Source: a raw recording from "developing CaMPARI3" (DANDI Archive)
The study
CaMPARI is a fluorescent calcium sensor that violet light converts permanently from green to red while calcium is high. Its fluorescence also dims reversibly on binding calcium, the opposite sign to GCaMP. The authors expressed CaMPARI1 and candidate variants in mice with viral vectors and compared them by two-photon imaging of visual cortex.

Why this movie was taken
It is a CaMPARI1 recording, the earlier sensor in that comparison. Mouse C13 (P60, local AAV injection), primary visual cortex, 160 µm deep by the recording's name, 950 nm excitation. Whether stimuli were shown, and whether photoconversion came before, is not stated. Left: fluorescence, fixed contrast; active neurons should darken. Right: same area, fall below each pixel's 85th percentile in this clip, in noise units (1 black, 30 white), so dimming appears white. 150 frames, 0 to 39.73 s, about 0.27 s apart, each averaging 8 raw frames (30 Hz), smoothed in time and space; central 492 × 492 px. Scale not recorded. The excerpt was chosen using the authors' traces, not at random. Motion and bleaching are uncorrected; these, stray light, vessel shadows and noise can also appear on the right.

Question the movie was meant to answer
Does CaMPARI1 fluorescence change over time in this field, where and when, and are any changes local to cells or shared across the field?

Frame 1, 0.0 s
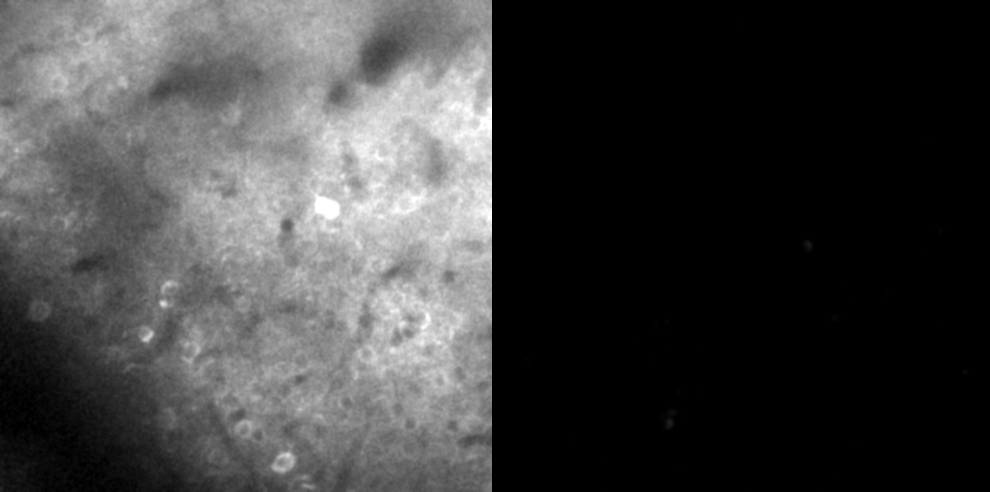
Neurons in the upper part of layer 2/3 of mouse visual cortex (probably, given the 160 µm depth) carry CaMPARI1, an EosFP-derived protein coupled to calmodulin and a calmodulin-binding peptide. When a neuron spikes, voltage-gated channels admit calcium; calmodulin binds it, and the resulting shape change dims the green chromophore until calcium is cleared. Violet light would make a permanent record, but here only the reversible dimming is being followed.

Several cell bodies appear as bright rings because the sensor fills the cytoplasm and is largely kept out of the nucleus. Between them, labelled dendrites and axons merge into a bright neuropil, so its signal pools many cells. Small dark gaps are probably unlabelled cell bodies or vessels cut across, and the broader dark patches are likely shadows of overlying vessels. The saturated body near the centre may be an overfilled or unhealthy cell, and its dimming could be hidden by saturation. One corner gives almost no signal, from shading or poor expression.

Most of the field now sits near its own upper fluorescence level, consistent with low resting calcium. Only faint, cell-sized spots of dimming appear, one beside a weak ring in the lower part of the field, too weak to call activity. The test is whether later dimming stays within single cells or spreads through the neuropil.

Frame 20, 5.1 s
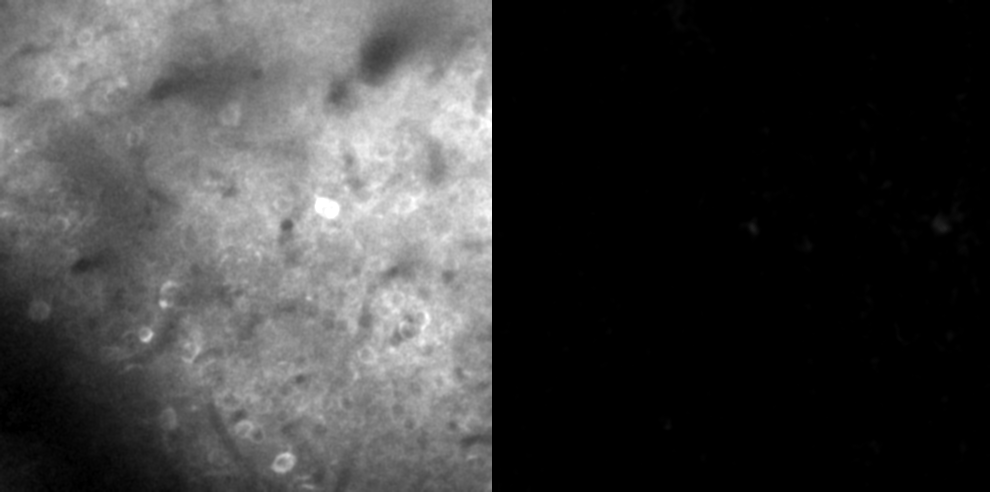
One small patch near the right edge may be an active cell, or a cluster of processes, taking up calcium. Its dimming is barely detectable at 2.7 s, clear by 3.5 s and still present at 5.1 s. Repeated spiking could keep calmodulin loaded for this long, and CaMPARI1's slow calcium release could prolong the dimming further. The patch lies in dense neuropil without a clear nuclear ring, so I can't assign it to one soma.

A second spot, beside the dark gap left of the saturated body, is evident only at 5.1 s. The weak ring low in the field does the opposite: its dimming largely fades by 1.6 s, as expected if calcium was being cleared.

These local changes are scattered and unsynchronised. Beneath them the whole field has lost about 3% of its fluorescence since 0 s, too little below its upper level to register as dimming. Bleaching or slow drift is the likelier cause of so gradual a loss, though a small step at about 5 s could be weak shared activity. Several rings also change sharpness, suggesting a slight focal shift that could produce weak local dimming, including the fine speckle now appearing on the right side of the tissue.

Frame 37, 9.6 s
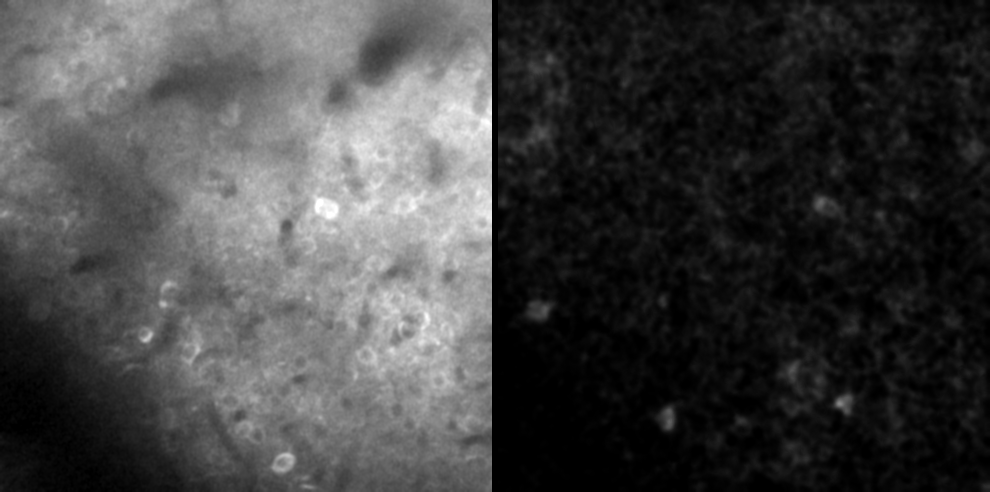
The neuropil across most of the labelled field now dims together, probably because many axons and dendrites take up calcium at once. Mean fluorescence falls about 4% between 8.0 and 9.6 s, fastest near 8.7 s. Other recordings in this dataset argue that the timing is imposed from outside: in two other mice, one recorded during visual stimulation, the field also falls fastest 8.6–8.7 s after the start. Moving gratings drive strong, coherent neuropil responses in mouse layer 2/3 (PMC5519560), and a related CaMPARI study showed 4 s gratings separated by grey screens of 4 or 8 s (PMC9871923). A stimulus here is therefore likely, although none is recorded.

Several labelled cells dim more strongly than the neuropil. The faint cell beside the dark corner sinks toward the background, and the low ring deepens a dimming it began near 5.9 s, before the shared drop. A small dark-centred cell in the lower field, between the bottom ring and the right-hand cluster, dims from 8.8 s and is already about 7% down relative to its surroundings. The saturated body's interior shows because its brightness has dropped below saturation.

The tissue also shifts slightly, so movement may add to some cells' dimming. The two spots noted at 5.1 s fade by 7.5 s, before the shared drop, so brief local calcium there remains possible.

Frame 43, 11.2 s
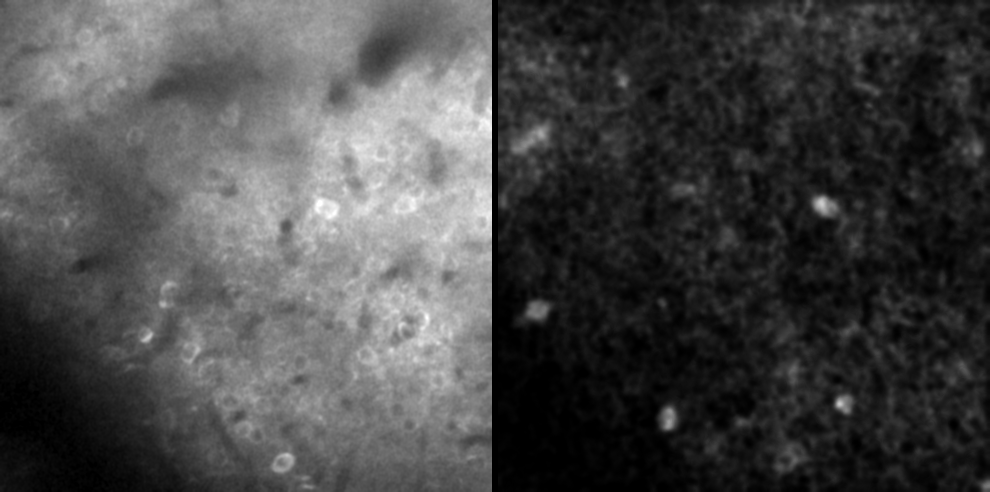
The shared calcium response is probably still building: neuropil keeps dimming from 9.6 to 11.2 s, by about 2% more, with no new onset. If the tissue were mainly passing to another depth, structures entering the plane should brighten, but almost none of the labelled area does. Some rings become easier to see, including one beside the vessel shadow in the upper left, because they dim no more than the neuropil while light from around them falls. In-plane displacement stays well under one image pixel.

Particular cells respond beyond the neuropil. The small dark-centred cell in the lower field reaches its strongest dimming at 10.4–10.9 s, about 10% below its surroundings, and the loss surrounds its nucleus, as cytoplasmic calcium should produce. The low ring and the faint cell beside the dark corner also deepen, and an elongated patch near the left edge strengthens from 9.9 s. The saturated body dims enough for a darker centre to show. A compact bright spot in the upper left fades too, perhaps an active process or one leaving the plane.

Calcium need not explain all of the neuropil dimming. In V1, gratings also dim plain GFP in two-photon images because blood in widened vessels absorbs light (PMC12119086), so part of the shared fall may be haemodynamic.

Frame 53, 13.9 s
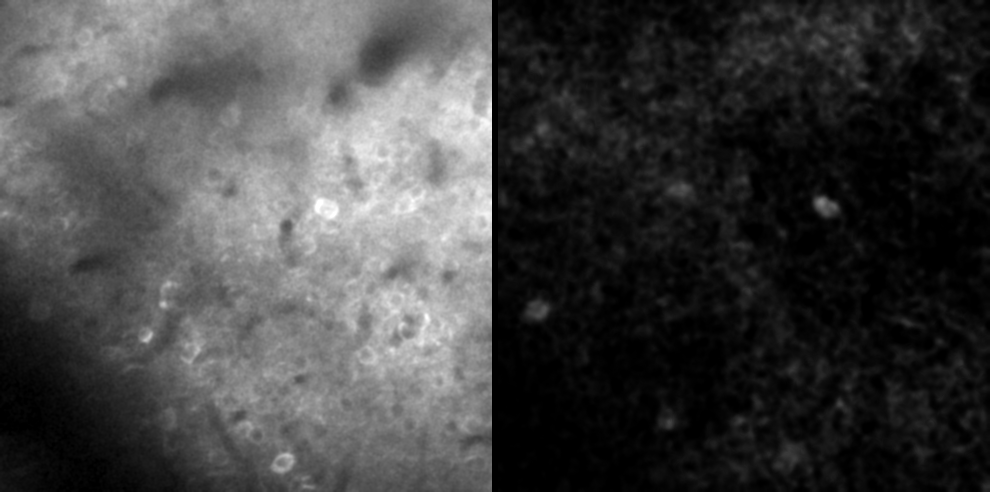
The population response is probably ending, and calcium clears from many processes together. Neuropil is dimmest at about 12.0 s, then regains roughly 3% of its fluorescence by 13.9 s, most completely around and to the right of the saturated body, leaving a weak deficit along the upper edge. A fall from about 8 s and a recovery from about 12 s would fit a 4 s stimulus, the duration used in a related CaMPARI study (PMC9871923). CaMPARI1 is known to release calcium slowly (PMC6202339), so sensor brightness would trail calcium itself.

Cells recover at different times. The small dark-centred cell in the lower field started back first, from about 11 s, and by 13.9 s is within about 2% of its level relative to its surroundings. The elongated patch near the left edge fades by about 12.5–13.5 s, and the low ring regains much of its brightness and outline by 13.9 s. The faint cell beside the dark corner only begins to reappear. The saturated body is dimmest at about 12.3 s and remains the strongest dim spot.

Prolonged calcium loading could explain the laggards, but so could a small remaining displacement of a bright or isolated soma.

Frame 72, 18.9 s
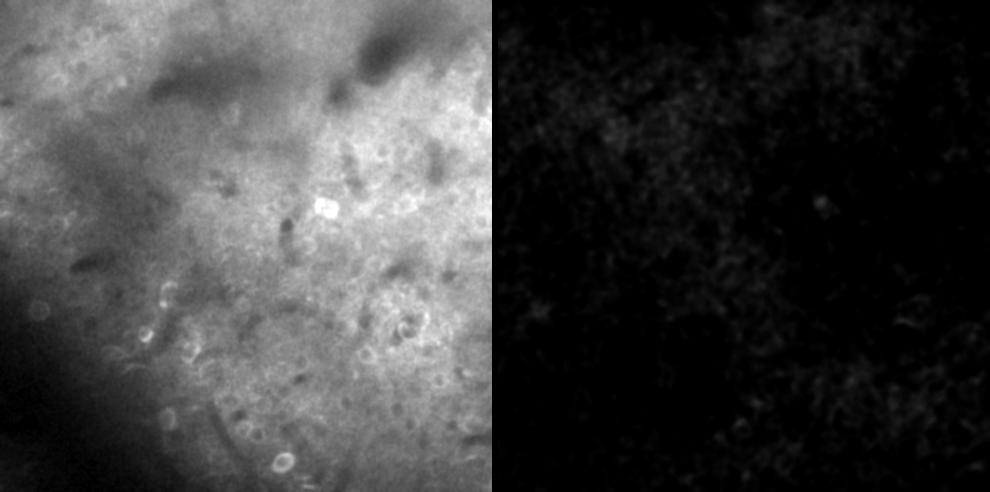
The cells and neuropil continue their slow return toward rest, and no new activity stands out. Mean fluorescence climbs only about 2% between 13.9 and 18.9 s, pausing around 15–16 s, and does not regain its level before the shared fall. The saturated body recovers gradually, its dimming almost gone by 18.9 s as it brightens back toward saturation. The faint cell beside the dark corner lags: it stays dim through 17.3 s, long after nearby neuropil recovered, then loses much of that dimming by 18.9 s and reappears as a ring. The low ring has recovered and is sharper too.

Vanishing and return of a ring do not by themselves favour movement. In another recording of this dataset made during visual stimulation, a ring-shaped neuron also sinks into the background and returns, as dimming with calcium predicts. The lagging cell could therefore hold calcium longer, or its sensor could release it slowly, but a thin, isolated soma against dark background is also sensitive to small depth errors.

Weak diffuse dimming lingers in the upper-left neuropil, strongest in a patch around 15.5–17.3 s, and in the lower right, but isn't resolved into cells.

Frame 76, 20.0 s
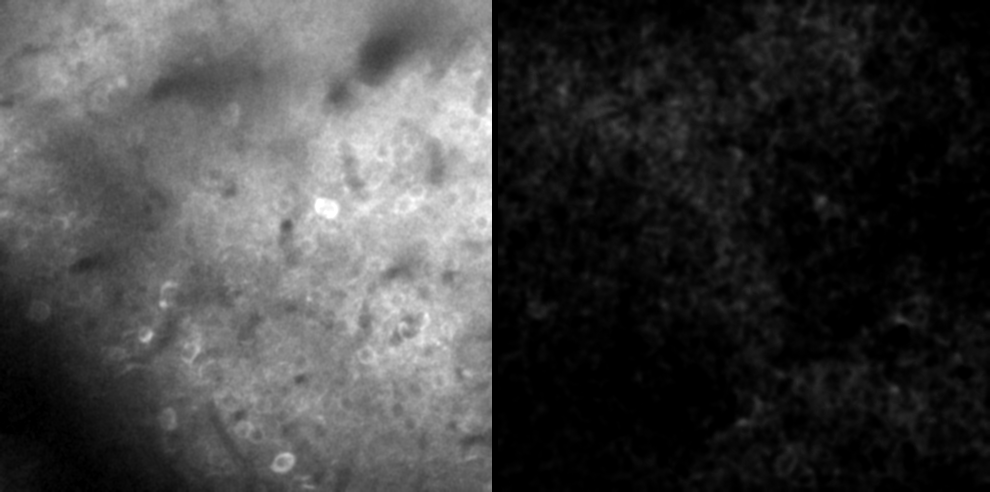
A second shared dimming begins in the neuropil and is probably the start of another population response. Fluorescence is level until about 19.5 s, then falls about 1.5% by 20.0 s, in the upper-left and lower-right neuropil first to become visible. The onset is abrupt compared with the preceding 6 s of recovery, which is easier to explain by synchronous drive than by slow drift of the tissue. The dimming is still far weaker than at 11.2 s and has no cellular centre.

The saturated body has not yet followed and remains close to its brightest. The faint cell beside the dark corner is still visible but blurs slightly.

The strongest cell-linked dimming is a thin crescent in the right-hand cluster, and a faint outline appears around the bright ring near the bottom. The crescent has been deepening since early in the clip without recovering as the neuropil does, so it more likely marks displaced membrane and cytoplasm than calcium, which should dim a soma's whole cytoplasmic ring. No neuron yet shows a convincing separate response.

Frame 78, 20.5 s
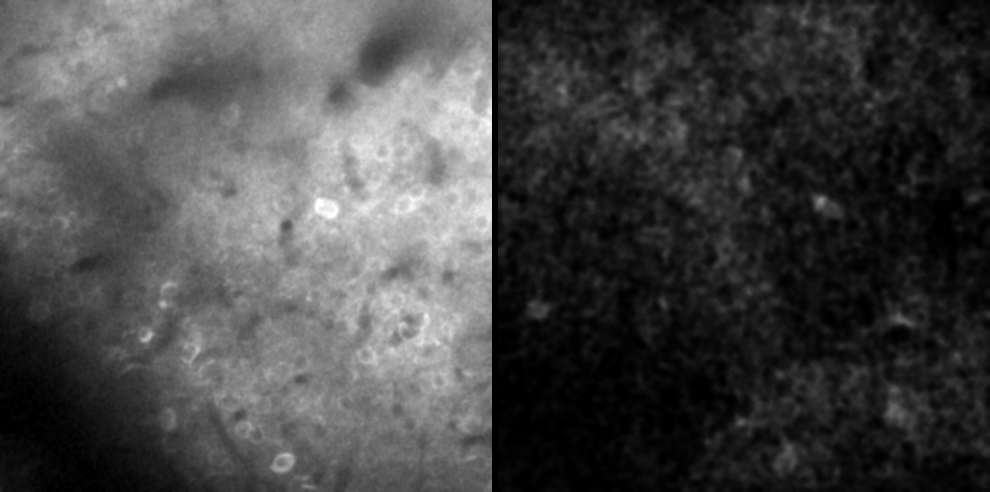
A second population response is now sweeping the neuropil. Fluorescence falls at about 4% per second between 20.0 and 20.5 s, the steepest change so far, still strongest in the upper left and lower right but now also across the centre and lower left. It follows the first steep fall by almost 12 s. The two recordings from other mice that begin at the same point in their runs also fall near 20.6 s, one of them during visual stimulation. A rhythm generated within each brain would hardly keep the same clock in different mice, so a stimulus repeating every 12 s is the most likely pacemaker.

Some cells that responded at 9.6 s respond again: the faint cell beside the dark corner sinks toward the background, and the saturated body dims, more along one side, as its interior drops below saturation.

A different local response also appears. A compact, cell-sized patch in the lower right is faint at 20.3 s and clearer at 20.5 s, already dimming more than the neuropil around it, although it did not stand out in the first cycle. Dimming at the bright bottom ring broadens beyond an outline, so calcium loading may be starting there too.

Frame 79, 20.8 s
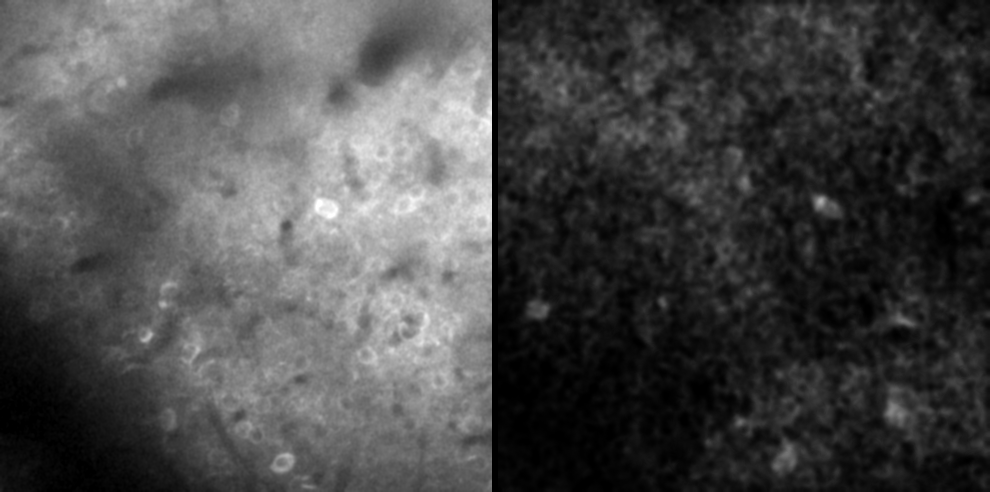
The response keeps building, and several neurons now dim beyond the neuropil. Field fluorescence drops about 1% more since 20.5 s, bringing the fall to nearly 5% in little over a second. Such an onset suits synchronous drive of many processes better than slow movement.

The compact lower-right patch is close to its strongest, almost 6% below its surroundings. It surrounds a small dark gap that was already there, which is probably the cell's nucleus, so the loss is in its cytoplasm, as calcium should produce.

The faint streak newly visible below the saturated body coincides with a weakly labelled ring there. That ring has dimmed almost 7% relative to its surroundings since 19.7 s and no bright structure shifts into its place, making it a likely active neuron.

The faint cell beside the dark corner and the bright bottom ring also deepen. The saturated body dims further, still more at one end than the other. Calcium spreading through a soma should load its cytoplasm more evenly, so displacement may contribute there.

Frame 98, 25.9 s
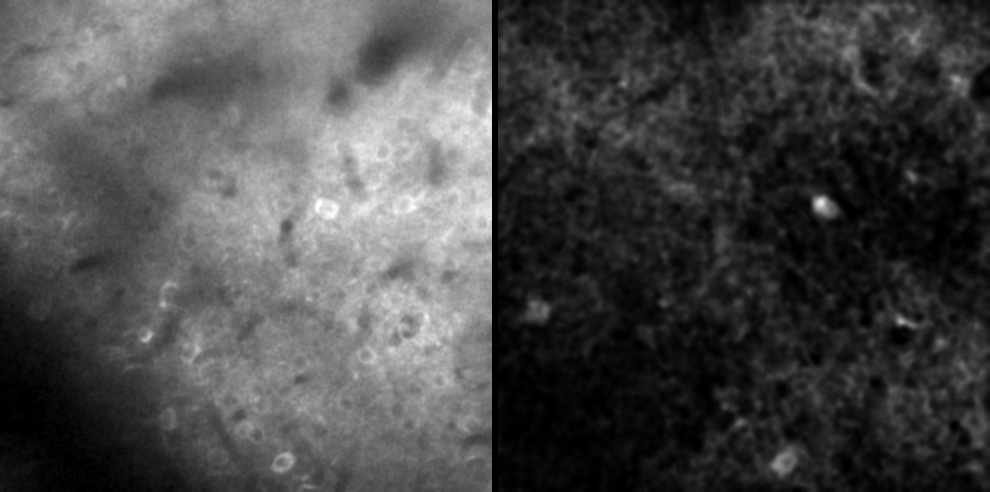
The second response reaches its plateau and begins to clear, with individual neurons showing clearer calcium-like dimming than in the first. Neuropil is dimmest from about 21.6 to 24.0 s, then regains little more than 1% by 25.9 s. It therefore fell within 2 s but recovers slowly, as a rapid calcium rise and slow sensor release would produce.

The bottom ring is the strongest candidate. It dims from 20.8 s to about 10% below its surroundings at 22.4–24.3 s, around its whole cytoplasm, while its shape and position hold; it barely exceeded the neuropil in the first response. The weakly labelled ring below the saturated body stays about 8% down until 24 s and has largely recovered by 25.6 s. The compact lower-right cell responds more briefly, losing half its extra dimming by about 22.4 s and the rest by 25.6 s. The saturated body, the faint cell beside the dark corner and the low ring dim in both responses.

Different cells joining different cycles argues against one repeated focal shift. It would suit direction-tuned neurons if the stimulus changed, but no stimulus record confirms that. In the right-hand cluster, the thin crescent gains an adjoining area of relative brightening, which displacement explains better.

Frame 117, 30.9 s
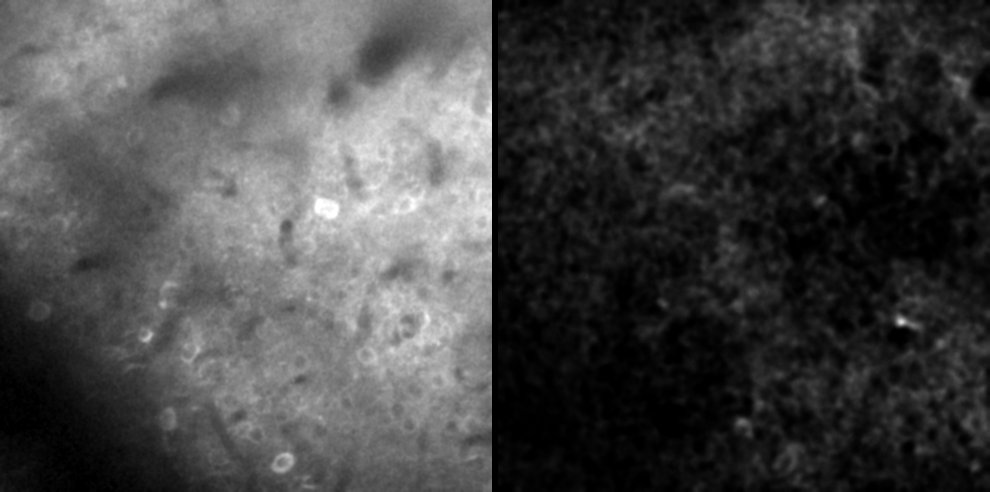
The second response is probably clearing, slowly and cell by cell. Field fluorescence recovers only about 1.5% between 25.9 and 30.9 s and stays below its level before this response. The saturated body recovers first, losing most of its dimming by about 28.3 s. The bottom ring returns steadily, from about 4% below its surroundings at 26 s to level with them by 30.9 s, and its last dimming is ring-shaped, as expected from cytoplasmic sensor. The faint cell beside the dark corner reappears by 30.9 s. CaMPARI1's slow calcium release could draw out all three, and small displacements could modify them.

Tissue drift is also present. The small ring beside the bottom ring softens and leaves a spot of dimming, while the thin edge in the right-hand cluster strengthens as the others recover; neither follows the shared response. The incomplete recovery of the whole field may come from such drift, from bleaching or from calcium not fully cleared. A compact upper-left patch around 28.3–29.3 s soon blends into the easing neuropil.

The two responses began close to 12 s apart. Vessel-diameter oscillations near 0.1 Hz are known in cortex, but a spontaneous rhythm would not explain why recordings from different mice share this timing.

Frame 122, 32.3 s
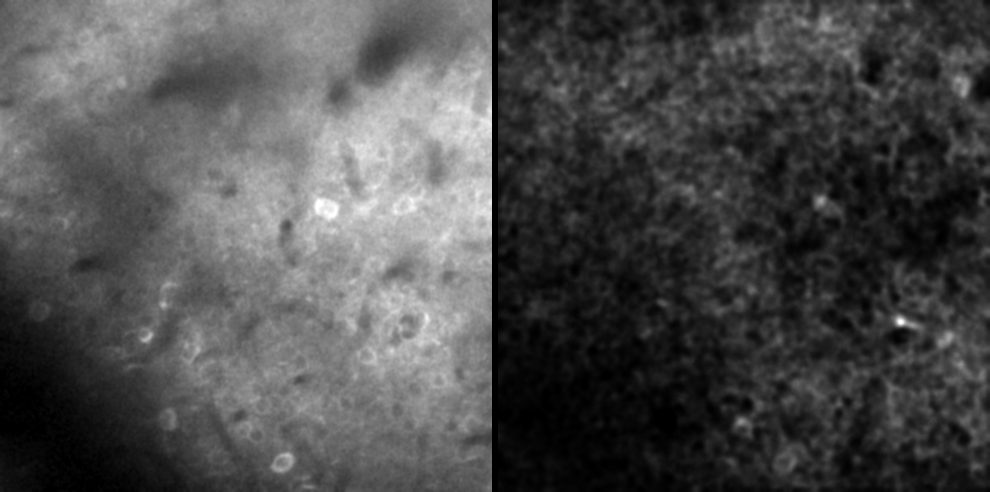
A third population response is probably starting, since the neuropil dims again from about 31.3 s until most of the labelled field is affected. The fall, about 2% per second at its steepest, is gentler than at 20.5 s. The steepest falls now lie at 8.7, 20.4 and 32.1 s, and the two comparable recordings from other mice fall at 32.2 and 32.7 s. This keeps to the same 12 s clock and again points to a repeated stimulus. A haemodynamic response to that stimulus could also contribute.

The saturated body again dims on one side while its interior drops below saturation. The faint cell beside the dark corner stays visible, so it has barely joined this response. The thin edge in the right-hand cluster barely changes beside its adjoining area of relative brightening, unlike a calcium transient.

A compact patch between that cluster and the right edge emerges between 31.2 and 32.0 s. No soma outlines it, and it rises with the surrounding neuropil, so I can't call it an active neuron. The weakly labelled ring and the lower-right cell that responded at 20.8 s show no separate dimming yet.

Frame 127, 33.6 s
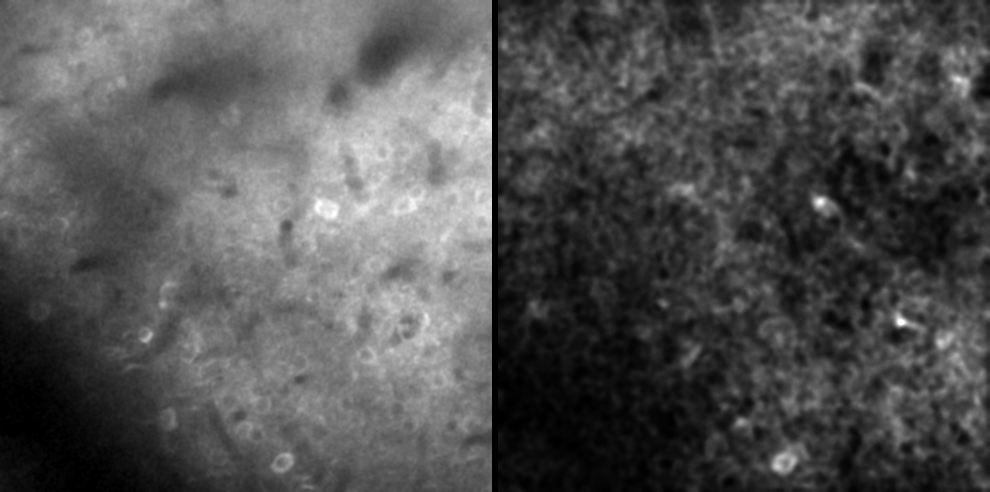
The third response deepens, and a neuron that had not stood out before begins to respond. In the lower-left group of labelled cells, a ring beside several bright somata starts dimming at about 32.8 s, is nearly 3% below its surroundings by 33.3 s and still deepening at 33.6 s. Its bright cytoplasm loses contrast while neighbouring rings keep theirs, so this looks like calcium in one cell rather than a shift of the group. During the first two responses it dimmed no more than the neuropil around it.

The bottom ring also dims around its whole cytoplasm from about 32.8 s, with its outline sharp, as it did in the second response. Its recurrence in step with the neuropil suits a neuron driven by the same input.

Neuropil dims in small steps through 33.6 s, most in the upper left and lower right, while the saturated body dims more strongly on one side. The faint cell beside the dark corner starts to dim but stays visible. The weakly labelled ring below the saturated body, active at 20.8 s, does not respond strongly again. A fainter ring of dimming mid-field, left of the right-hand cluster, barely exceeds the surrounding neuropil and remains uncertain.

